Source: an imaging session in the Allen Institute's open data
# Excited by each picture, quieted by the stream: inhibitory neurons of visual cortex on a day of new images

Most of the inhibitory neurons in this patch of mouse visual cortex responded to a flashed picture with a brief rise in activity. Yet near the cortical surface, more than half were busier when there was nothing to see. Their responses were ripples on a level that stayed low while the pictures kept coming. When the pictures stopped, these cells climbed within seconds and stayed high for minutes.

The same population held a surprisingly long memory. The task required the mouse to remember a picture for half a second, but the cells' response still depended on whether that picture had last appeared one minute ago or several. Both observations come from one session in one mouse.

## The circuit and the experiment

Inhibitory neurons in primary visual cortex divide their work. Parvalbumin (PV) cells restrain the cell bodies of excitatory neurons, and somatostatin (SST) cells restrain their dendrites. Cells containing vasoactive intestinal peptide (VIP) mainly inhibit SST cells, which inhibit them in return. Layer 1, just under the surface, has its own inhibitory cells among the fibres arriving from other brain areas. In this mouse, a male of nearly five months, all these classes could make the calcium indicator jGCaMP8s. They cannot be told apart here, so every class name attached to a recorded cell below is a guess.

A two-photon microscope followed eight planes, 36 to 290 µm deep, about 11 times a second. The tissue drifted over the hour, so the numbers describe the 259 of about 450 cell bodies whose brightness stayed within a factor of two. Of these, 160 are "upper" cells (36–154 µm) and 99 are "deeper" cells (182–290 µm). The 33 in the top plane stand for layer 1. Activity is the change in fluorescence as a percentage of its resting value. A "response" is the rise 0.1–0.4 s after a picture appears.

For an hour, one of eight natural pictures flashed for 250 ms every 750 ms. It repeated several times and then changed, and a lick after the change earned water. About 4% of flashes were left out. Five minutes of blank grey screen came before and after the task, and a short film closed the session. By the protocol, this was the mouse's first day with these eight pictures after training on others.

The mouse caught 103 of 281 changes, typically in 0.50 s, and licked at 5% of ordinary repeats. Its success fell from 59% in the first twenty minutes to 14% in the last ten. Although it sat on a wheel, it ran faster than 5 cm/s for less than 0.2% of the task. It fidgeted instead.

## Upper cells are more active without pictures

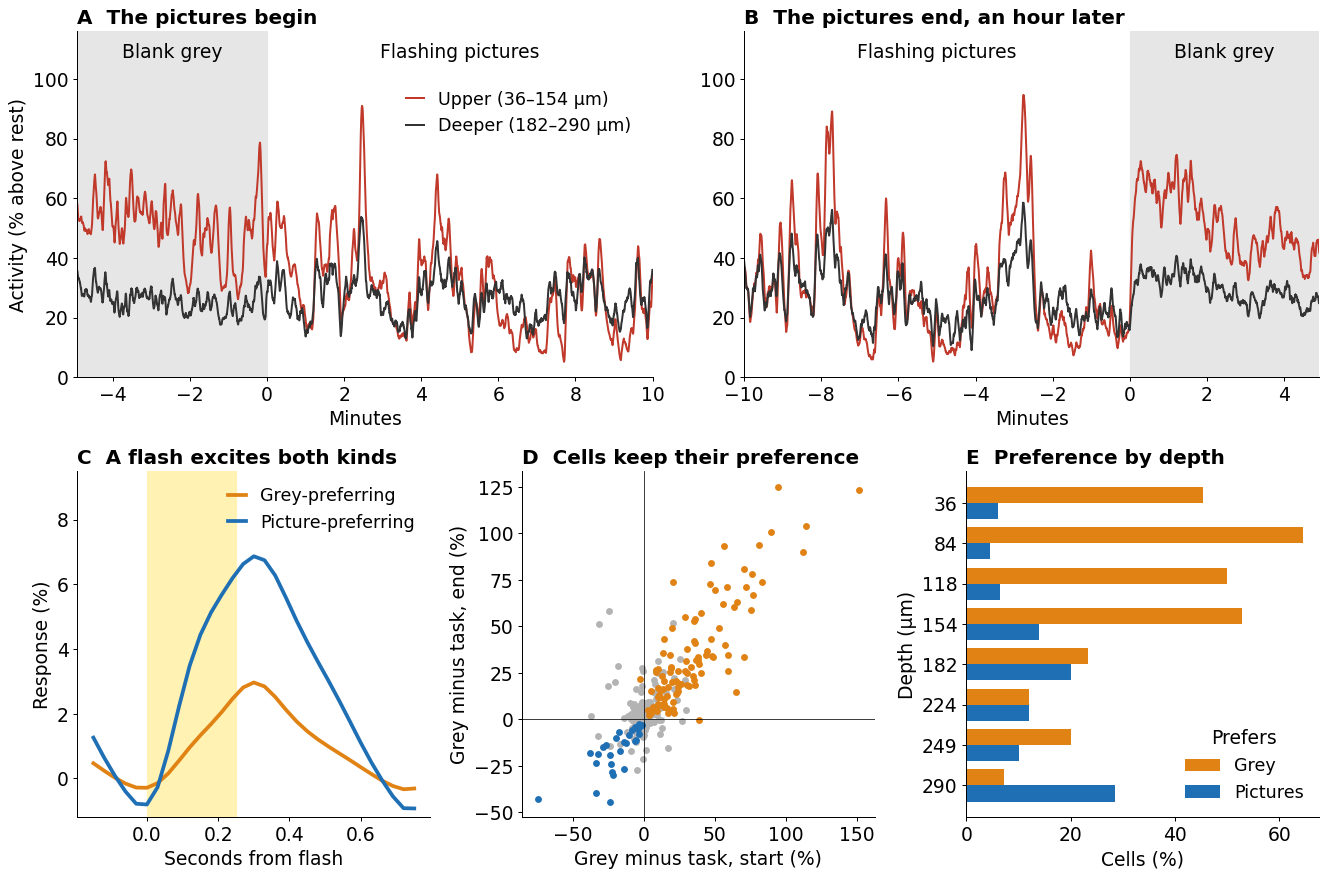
After a repeated flash, 231 cells (89%) rose and only 7 fell. The mean response was 3.4%. Two thirds of all cells rose reliably more than they did at the same moment when the flash was left out. Judged flash by flash, the pictures mainly drive inhibitory cells.

The blank periods show otherwise (panels A and B). The median upper cell was 15% brighter on the grey screen than in the adjoining ten minutes of the task, against 1% for the median deeper cell. In 103 cells the excess was larger than any comparable difference between stretches of the task itself. These grey-preferring cells made up 54% of the upper population and 17% of the deeper one (E). Ninety of them rose after a flash (C), and about half rose reliably more with the flash than without it. But their median response was only 2%, while their level during the stream was 28% lower than on grey. In 100 of the 103, even the peak of the average flash response stayed below the level on grey.

Another 28 cells preferred the pictures. They were about twice as common in the deeper planes, had slightly wider cell bodies (14.4 against 12.7 µm) and gave larger flash responses (5.3%).

Cells largely kept their preference from the start of the task to the end (D; rank correlation 0.77). Fading of the indicator cannot explain this, since one grey period came before the pictures and the other after. Nor can fidgeting: at matched amounts of wheel movement, the upper cells' excess was 16%. The glow of surrounding fibres does inflate the share of cells that rise after a flash, which falls from 89% to 77% when that glow is removed more strictly. The grey preference survived in 99 of the 103.

The likely arrangement is fast excitation laid over a slower, stronger suppression. Other work shows that VIP cells favour weak stimuli and are suppressed by stronger ones, while SST cells do the opposite (Millman and colleagues, eLife, 2020). A rarer class, the Sncg cells, is also suppressed by visual stimuli (Bugeon and colleagues, Nature, 2022). My guess is that the picture-preferring cells include SST cells that hold down their upper neighbours. However, the grey periods also lacked a task, so a change in the animal's state may contribute. Vision did not always suppress these cells, either. Upper cells stayed near their grey level for the first half minute of pictures. The first showing of the film lifted them above that level, and only later showings brought them back down.

## A missing flash begins the return to the blank-screen level

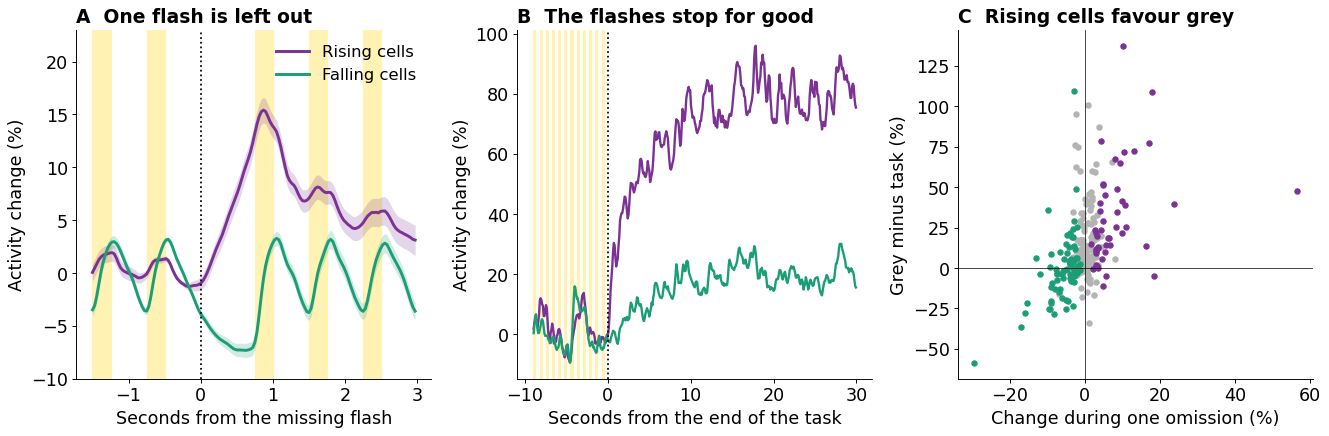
When a flash was left out, 47 cells (18%) ramped upward, by 8% on average, until the next picture turned them round. Another 82 sank. The pattern across cells was nearly identical in two separate halves of the omissions (correlation 0.95), and the ramp remained when the mouse neither moved nor licked. Panel A shows cells picked on one half of the omissions and measured on the other; yellow bars mark flashes.

In the rising cells, the small response to an ordinary flash looks like the start of this ramp, cut short by the picture. Over the first 0.4 s they rose as much without a flash as with one, and only about one in five was reliably driven by it.

Such ramps are well known in VIP cells (Garrett and colleagues, eLife, 2020), and it is tempting to read them as a signal that something expected has failed to happen. The end of the task offers a single test, because it begins exactly like an omission and then goes on. The rising cells kept climbing (B). They were halfway up after 1.6 s, reached a plateau after about ten seconds, and were still elevated five minutes later. The climb began from an unusually low level, and even the falling cells rose somewhat. Thirty-four of the 47 were grey-preferring cells. Across the population, a cell's behaviour in an omission predicted its preference for grey (C; rank correlation 0.52).

The sizes roughly fit as well. If the lingering effects of single missing flashes simply added up, the median rising cell should stand about 15–30% higher on a blank screen, depending on how long those effects are counted. It stood 23% higher. Release from suppression could therefore explain the ramp, although a fixed flash rhythm cannot exclude a role for expectation.

This account covers only a third of the grey-preferring cells. The other 69 showed no reliable rise within a single omission, and for the group as a whole a few seconds of summed effects fell well short of the level on grey. These cells, which include most of those truly excited by a flash, may be released more slowly, or depend on the animal's state.

## One repeat removes most of a change's advantage, and one gap partly restores it

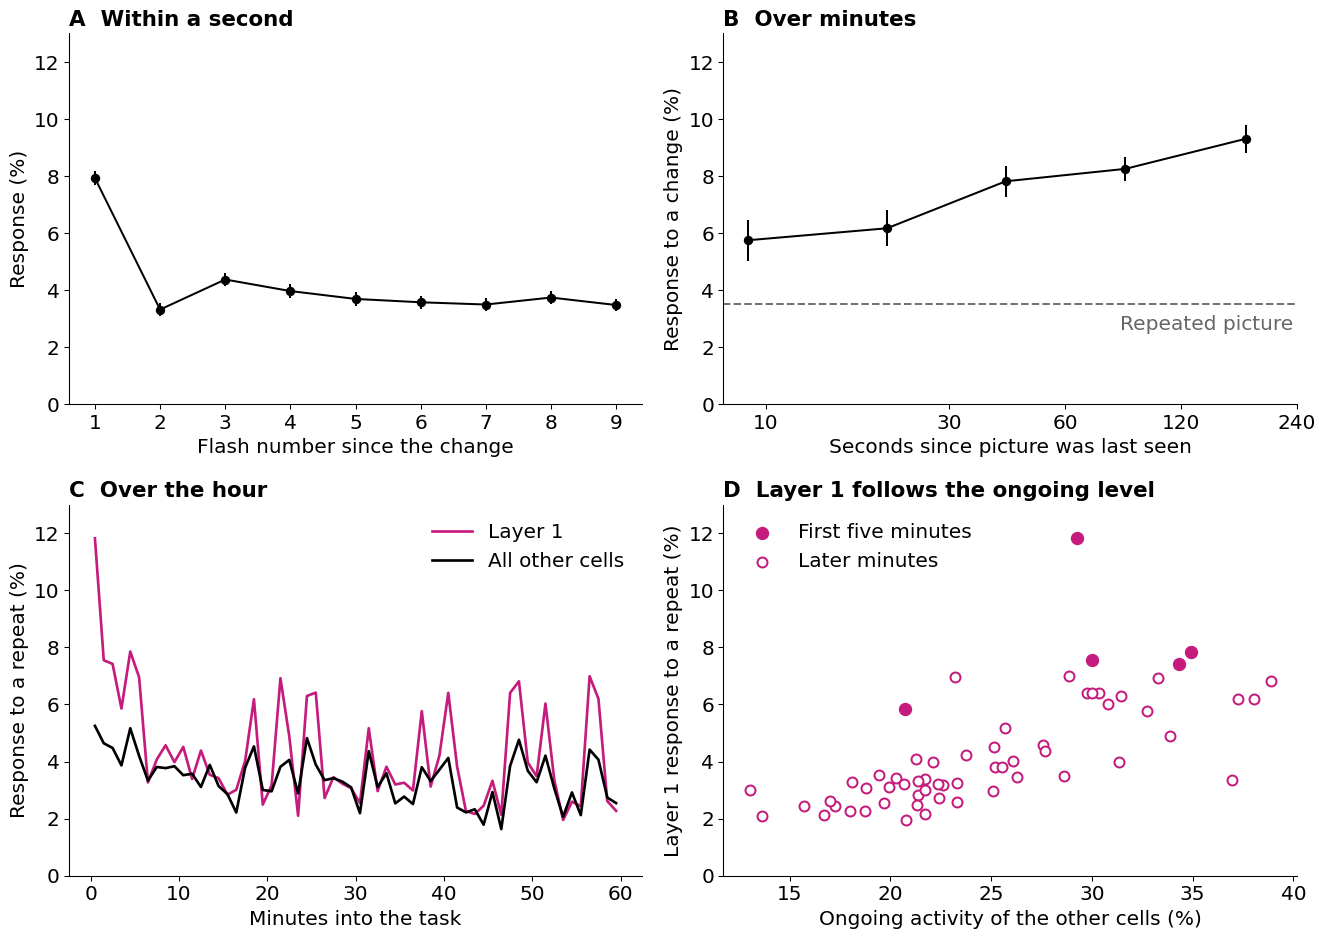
A changed picture evoked a response of 7.8%, 2.3 times that to a repeat. The increase was reliable in 212 cells, and no cell reliably preferred repeats. The response reached half its peak about 0.1 s after the picture appeared, well before any lick, and changes stood out even when the mouse sat still and ignored them. By the second flash the advantage had largely gone (A).

A short rest brought about half of it back. After an omission, the unchanged picture evoked 5.7%, or 1.7 times the usual response. The slow decay of the calcium signal exaggerates these ratios: in estimated firing they were 1.8 for a change and 1.3 after a gap. The mouse behaved as if it had been fooled. It licked at 27% of these returning pictures, compared with 5% of ordinary repeats and 1.5% of the gaps themselves.

This matches a published model in which synapses weaken with use and recover over about 1.5 s, so that a large response serves as the signal for change (Hu and colleagues, PLoS Computational Biology, 2021). That study found the same licking error. The inhibitory cells here probably inherit much of this fast adaptation from their excitatory inputs.

## The cells remember a picture for minutes

Fast recovery is only part of what happens. With eight pictures in rotation, each returned after an absence of between 8 s and nearly 8 minutes, and the longer it had been away, the harder it drove the cells (B). A picture seen within the last 15 s evoked 5.8%. After 30–60 s it evoked 7.8%, and after more than two minutes, 9.3%. The seven changes that introduced a picture for the very first time evoked about 11%.

Each doubling of the absence added about a tenth of the average change response. The relation held across 279 changes after allowing for which picture appeared, which it replaced, the time in the session, movement and ongoing activity (correlation 0.35, p < 0.001). It ran in the same direction in 222 of the 259 cells, was equally strong in both halves of the hour, and held even among absences longer than a minute.

The trace belonged to the particular picture: others were flashing throughout the interval, and how long they had been away made no difference. It also outlasted the fast adaptation, and was still visible at the fourth flash of the returning picture. Upper and deeper cells gained similar amounts per doubling, which made up 14% of the upper cells' smaller response and 8% of the deeper cells'.

A synapse that recovers in a second or two cannot hold this memory. A second, slower form of adaptation in picture-selective excitatory neurons could, and so could feedback from areas that track recent experience. The recording does not separate these, nor does it distinguish elapsed time from the number of intervening pictures. The mouse may have benefited. It caught 44% of changes to a picture absent for more than a minute and 28% of the rest, although this trend was only marginally reliable.

## Layer 1 responds most at the start, and again when the population is active

Responses to repeated pictures averaged 5.0% in the first five minutes and 3.2% afterwards. Layer 1 cells changed most (C). Their response was three times its later size in the first minute, and 2.1 times over the first five minutes, compared with 1.5 times in the other cells. The excess was gone after about six minutes, a fall too early and too uniform in direction to resemble tissue drift. Movement and ongoing activity accounted for about a quarter of it. Responses to changes fell by about as many percentage points, so the decline was not specific to repeats.

The layer 1 response never became steady. For the rest of the hour it followed the ongoing activity of the other cells (D; correlation 0.76 from minute to minute). It was 2.1% in the quietest fifth of the time and 6.8% in the most active fifth, approaching the 8% of the opening five minutes. The other cells' response roughly doubled between the same two states.

The omission ramp grew from 5% in the first ten minutes to 9% thereafter, but cells without a ramp shifted upward just as much. VIP cells are known to be driven by new pictures and to ramp during gaps between familiar ones (Garrett and colleagues, 2020). That comparison was made between sessions, and the shift here is too general to show the same switch happening within one.

Layer 1 inhibitory cells sit among long-range inputs and, in auditory cortex, change with learning (Abs and colleagues, Neuron, 2018), so they are plausible recipients of novelty and arousal signals. That remains a guess. Without a familiar-picture session for comparison, fading novelty cannot be separated from settling into any hour of flashes.

## A sitting mouse has large shared swings of inhibition

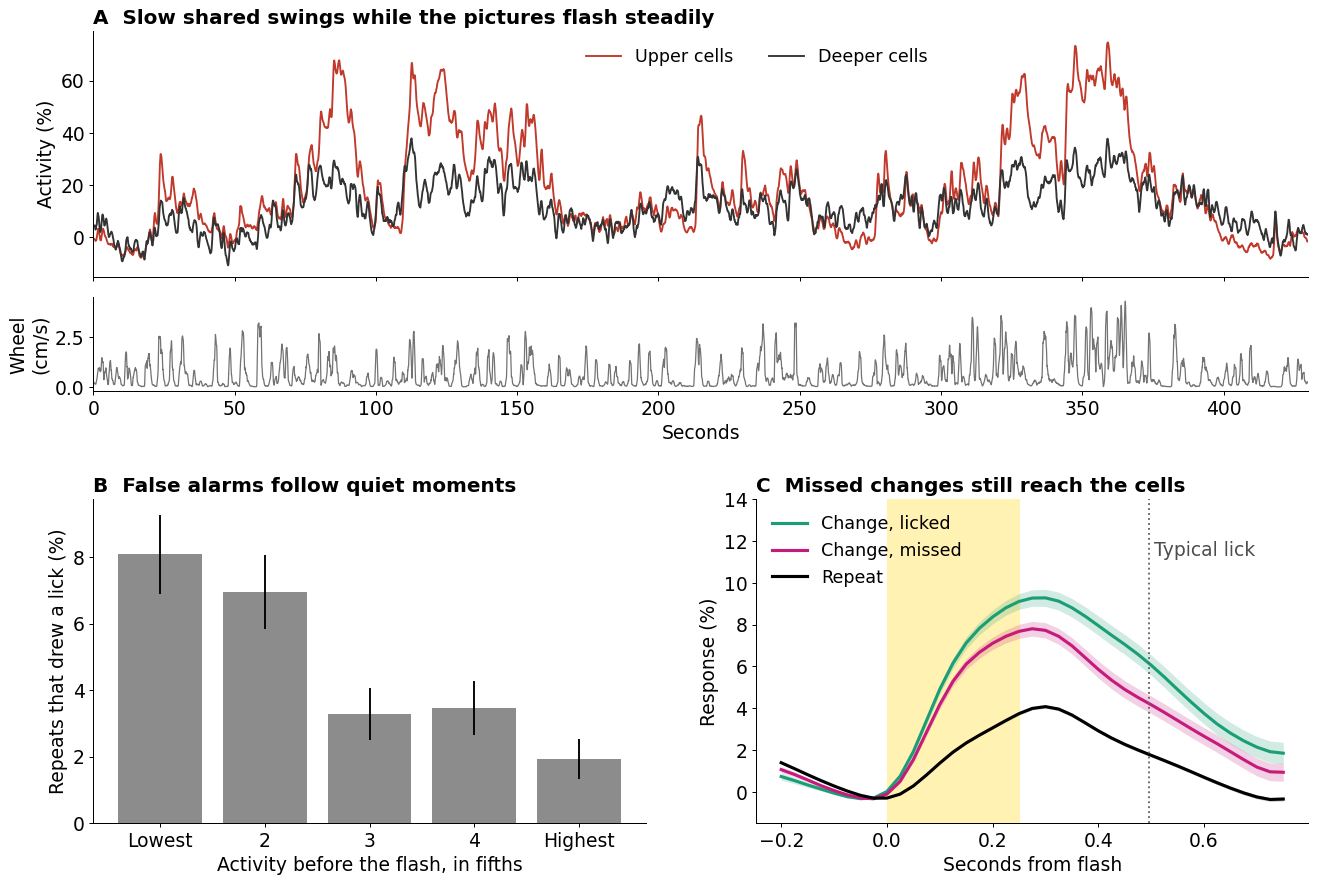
The largest swings during the task had little to do with the pictures. The population rose and fell together in episodes lasting tens of seconds (A). One shared pattern accounted for 39% of the cells' variation from one flash cycle to the next, against 2% when their timing was scrambled, and 250 of the 259 cells moved with it. Upper cells ranged over about 46 percentage points and deeper cells over 26, many times the response to a flash. Grey-preferring cells followed the swings closely (median correlation 0.70), and picture-preferring cells more loosely (0.38).

Very small movements came with large signals. An isolated fidget, typically moving the wheel about a centimetre, was followed half a second later by a 7% rise, comparable to the response to a changed picture. It reliably raised 226 cells and lowered none. Movement of the tissue through the focus should have brightened some cells and dimmed others. Recent wheel movement predicted 37% of the variation in the population's level in stretches of the task set aside for testing. The sequence of pictures, changes and omissions predicted 4%.

Many cells also rose about a second after a reward. That rise coincided with a burst of fidgeting, and most of it disappeared once movement was taken into account. The session gives no firm evidence for a separate reward signal.

The probable source of the swings is arousal. Acetylcholine rises in active states, and the inhibitory types that fire most during arousal tend to have more axon in layer 1 and fewer receptors through which acetylcholine inhibits (Bugeon and colleagues, 2022). No pupil measurement was available to confirm this. What the session shows is that the swings need no running.

## Quiet precedes false alarms, and missed changes still arrive

One might expect impulsive licks to come from an aroused cortex. Here they followed quiet. When the population had been in its lowest fifth of activity over the preceding 1.5 s, the mouse licked at 8.1% of repeats. In the highest fifth it licked at 1.9% (B). The dip was deepest about a second before the flash, when the wheel was moving half as much as usual. The wheel and the cells then began to stir before the picture appeared.

Allowing for wheel movement removed at most about a third of the association. Real changes also tended to be caught more often after quiet (47% against 32%), though not reliably. The quiet may reflect a mouse holding still and preparing to lick. Nothing here shows that reduced inhibition causes the lick.

Real changes evoked slightly more activity when they were caught: 7.0% against 6.0% in the first quarter second, before the tongue arrived (C). This difference survived allowance for the picture, the time and movement, but was marginal once the longer absence of the caught pictures was counted too (p = 0.07). Missed changes still evoked well over twice the early response to a repeat. A readout of the population, tested on flashes it had not been trained on and set to mistake 5% of repeats for changes, detected 82% of the changes that the mouse caught and 71% of those it missed. Most failures therefore seem to have arisen beyond this circuit, in a mouse that was increasingly disinclined to respond.

## What the session suggests

These inhibitory neurons carried two kinds of signal. Their brief responses reported how fresh a picture was, over spans from one second to several minutes. Their standing level, which varied far more, followed the animal's restlessness and, in the upper cells, dropped while pictures kept arriving. The two were linked, since flash responses grew when the shared level was high. They can also have opposite signs in the same neuron, so a cell that is excited by a flash may be quieter during the stream than without it. Whether this leaves excitatory neurons more or less inhibited depends on whom the upper cells contact, which this recording cannot show.

